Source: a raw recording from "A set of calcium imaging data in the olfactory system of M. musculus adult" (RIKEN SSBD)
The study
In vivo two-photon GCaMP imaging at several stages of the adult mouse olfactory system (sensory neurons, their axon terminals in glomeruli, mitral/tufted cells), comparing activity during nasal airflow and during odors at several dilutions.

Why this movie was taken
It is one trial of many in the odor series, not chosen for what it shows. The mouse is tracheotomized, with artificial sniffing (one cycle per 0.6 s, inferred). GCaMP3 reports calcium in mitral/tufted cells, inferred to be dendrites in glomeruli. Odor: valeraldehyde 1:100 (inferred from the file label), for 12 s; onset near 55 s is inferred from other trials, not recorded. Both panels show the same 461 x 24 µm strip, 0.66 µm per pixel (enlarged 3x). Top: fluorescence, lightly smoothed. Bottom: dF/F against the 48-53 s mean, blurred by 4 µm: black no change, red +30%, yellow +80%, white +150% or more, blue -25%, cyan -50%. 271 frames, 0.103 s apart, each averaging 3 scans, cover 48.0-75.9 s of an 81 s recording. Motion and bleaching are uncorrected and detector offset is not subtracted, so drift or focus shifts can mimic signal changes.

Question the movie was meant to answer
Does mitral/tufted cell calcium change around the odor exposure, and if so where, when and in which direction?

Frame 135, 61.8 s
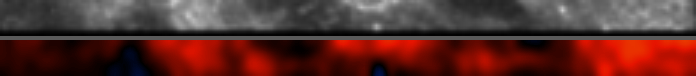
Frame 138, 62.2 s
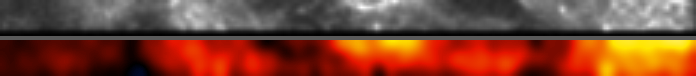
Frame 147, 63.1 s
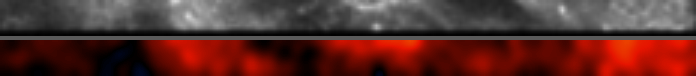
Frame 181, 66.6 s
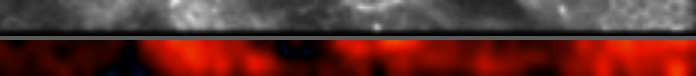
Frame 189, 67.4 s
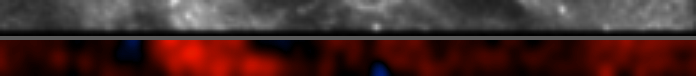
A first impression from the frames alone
The glomerulus that stays active longest is also the one that joins each sniff latest. Seen: during the odor the broad domain peaks about 0.16 s after the centre in each sniff and is weaker, yet it keeps responding for several seconds after the centre stops. Established: more strongly driven or more sensitive receptors usually give shorter latencies. Inference: residual odor would require the broad domain to be more sensitive than the centre, which conflicts with its late phase unless feed-forward inhibition or receptor block at high concentration suppresses its early part of the sniff. Alternatives are a different nasal deposition site with slow odor clearance, or an offset response not driven by odor. The notes treat lag and after-response separately; their conflict constrains the mechanism.

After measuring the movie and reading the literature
Late odor zone rebounds in shifted sniff rhythm
In one mouse smelling valeraldehyde, the imaged olfactory bulb zone that peaks latest in each sniff swelled again when the odor stopped (one trial of four only weakly), faded over 5-7 s and shifted about a third of a sniff later, in four trials of the same view.

The test that would decide the cause, a dilution series with receptor-terminal imaging, could not be run: every movie offered is valeraldehyde 1:100 from the same view in one mouse. What follows is a measured pattern with an untested cause.

The lag and after-response are real. The broad domain peaks 143-189 ms after the centre in each sniff, latest of six regions in 4/4 trials. It then outlasts the centre by 5-7 s. 'Weaker than the centre' is true of this movie but not of the other three in mean response.

Two features change the picture. First, the domain does not simply persist. Its calcium rises when the odor ends: strongly in two trials (24 to 42% and 44 to 74%), slightly in two (29 to 34%, not clear alone; 25 to 29%); its second half, broad B, rises in 4/4. Second, its sniff phase moves a further 176-233 ms later (broad B 198-255), 4/4. A simulated unchanging rhythm never gives more than 73 ms, and a control break within the odor gives at most 57 ms. The final position is near antiphase to the centre's faint airflow rhythm. The domain is not alone in shifting: the dim left region moves about 130 ms the other way in 4/4, and the centre shifts 58-82 ms, back to its pre-odor phase.

The first reader argued that persistence implies sensitivity, sensitivity implies earliness, and so lateness demands suppression. The rise at odor end supports suppression during odor more directly. But the conflict is loose: on the first sniff the lag is 67-86 ms, like two other regions; latency ranks can swap; and the in-odor and after-odor responses have different phases.

My preferred account (inference, about 45%) is residual odor with release from high-concentration suppression, as many sensitive mitral/tufted glomeruli respond less at high concentration. Against it: no sniff-by-sniff competition was found, and lag lengthening during decay is clear in only 2/4. A bulb-made OFF response (known in 2% of responding glomerular regions) and clean air washing off residual odor remain live.

Could processing have made this? Averaging three scans lowers rhythm amplitude but leaves about six samples per sniff and cannot shift one domain alone; x lies along the scan line, so scan delay is negligible (inference). The gray panel, decoded separately, gives the same jump. The uncorrected baseline would lower late signal, not raise it. One optical plane cannot separate neuropil from dendrites. The excerpt stops at 75.9 s, which only hides the tail.

New, if anything: the phase jump. The source paper could not be reached.

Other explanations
1. OFF or rebound response made in the bulb, no residual odor (about 25%). For: abrupt rise and phase change at odor end. Against: 5-7 s graded, sniff-locked decay.
2. Clean air washing off, or exhalation redistributing, desorbed odor at a different nasal site (about 20% as main cause; may coexist with the preferred account). For: the post-odor trough falls near the centre's airflow peak, near antiphase. Against: does not alone explain the rise.
3. Tonic after-discharge rhythmically suppressed by airflow-driven inhibition (about 7%). Fits the antiphase; but its rhythm (up to 14%) is large beside the 1-3% airflow rhythm of the centre after odor.
4. Return to the domain's own airflow mode (about 2%). Pre-odor rhythm is far weaker, and in 3/4 trials about 240-250 ms away in phase. In FOV3_12 broad A is only 66 ms away, from a noisy 2% baseline, so that trial cannot exclude it.
5. Motion, bleaching, display or excerpting artefact (about 1%). See full report.

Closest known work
Nearest opened: PMC3578271 (passages). Juxtaglomerular cells and glomerular regions, mouse; 2% of responding glomerular regions and 3% of cells show OFF responses. Same: calcium rise at odor end. Differs: mostly interneurons, and the passages read give no within-sniff phase; this domain responds both during and after odor. What is left as new: only the change of sniff phase at odor end.
PMC11908152 (passages opened): M/T glomeruli in awake mice; nearly half increase then decrease with concentration, more so in sensitive glomeruli. Supplies the release account; no sniff phase, model without temporal dynamics.
PMC12236928 (passages opened): early glomeruli suppress M/T cells of later ones; latency ranks can swap. Post-odor phase not in the passages read.
PMC6397952 (passages opened): some M/T cells respond to concentration decrements, like OFF cells. Single units, read from spike count per sniff.
PMC8059884 (passages opened): glomerulus-specific latency and glutamate signals that return slowly after odor. No offset phase jump in the passages read.
PMC5684307 (passages opened): affinity-to-latency hypothesis behind the claimed conflict.

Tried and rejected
- Phase jump produced by envelope detrending: rejected by simulation (largest false change 28-73 ms against 176-255 ms observed).
- Phase jump produced by an inexact sniff rate: rejected (150-250 ms over 1.660-1.669 Hz, broad A).
- Inverse sniff-to-sniff coupling of strong and broad domains: not found. The same test gives positive centre to centre-right coupling (0.26-0.88), so it can detect shared variation, but has no positive control for inhibition.
- Return to pre-odor airflow phase: rejected by size in 4/4 and by phase in 3/4.
- Spillover of centre light: tilts the in-odor lag across the domain (180 to 92 ms, main) but cannot make a phase later than both once the centre is silent.
- Lag lengthening during decay as a general rule: only 2/4.
- My earlier wording that only this domain changes phase: withdrawn, because the left region also shifts in 4/4.
- Dilution test: not possible, all offered movies are 1:100.

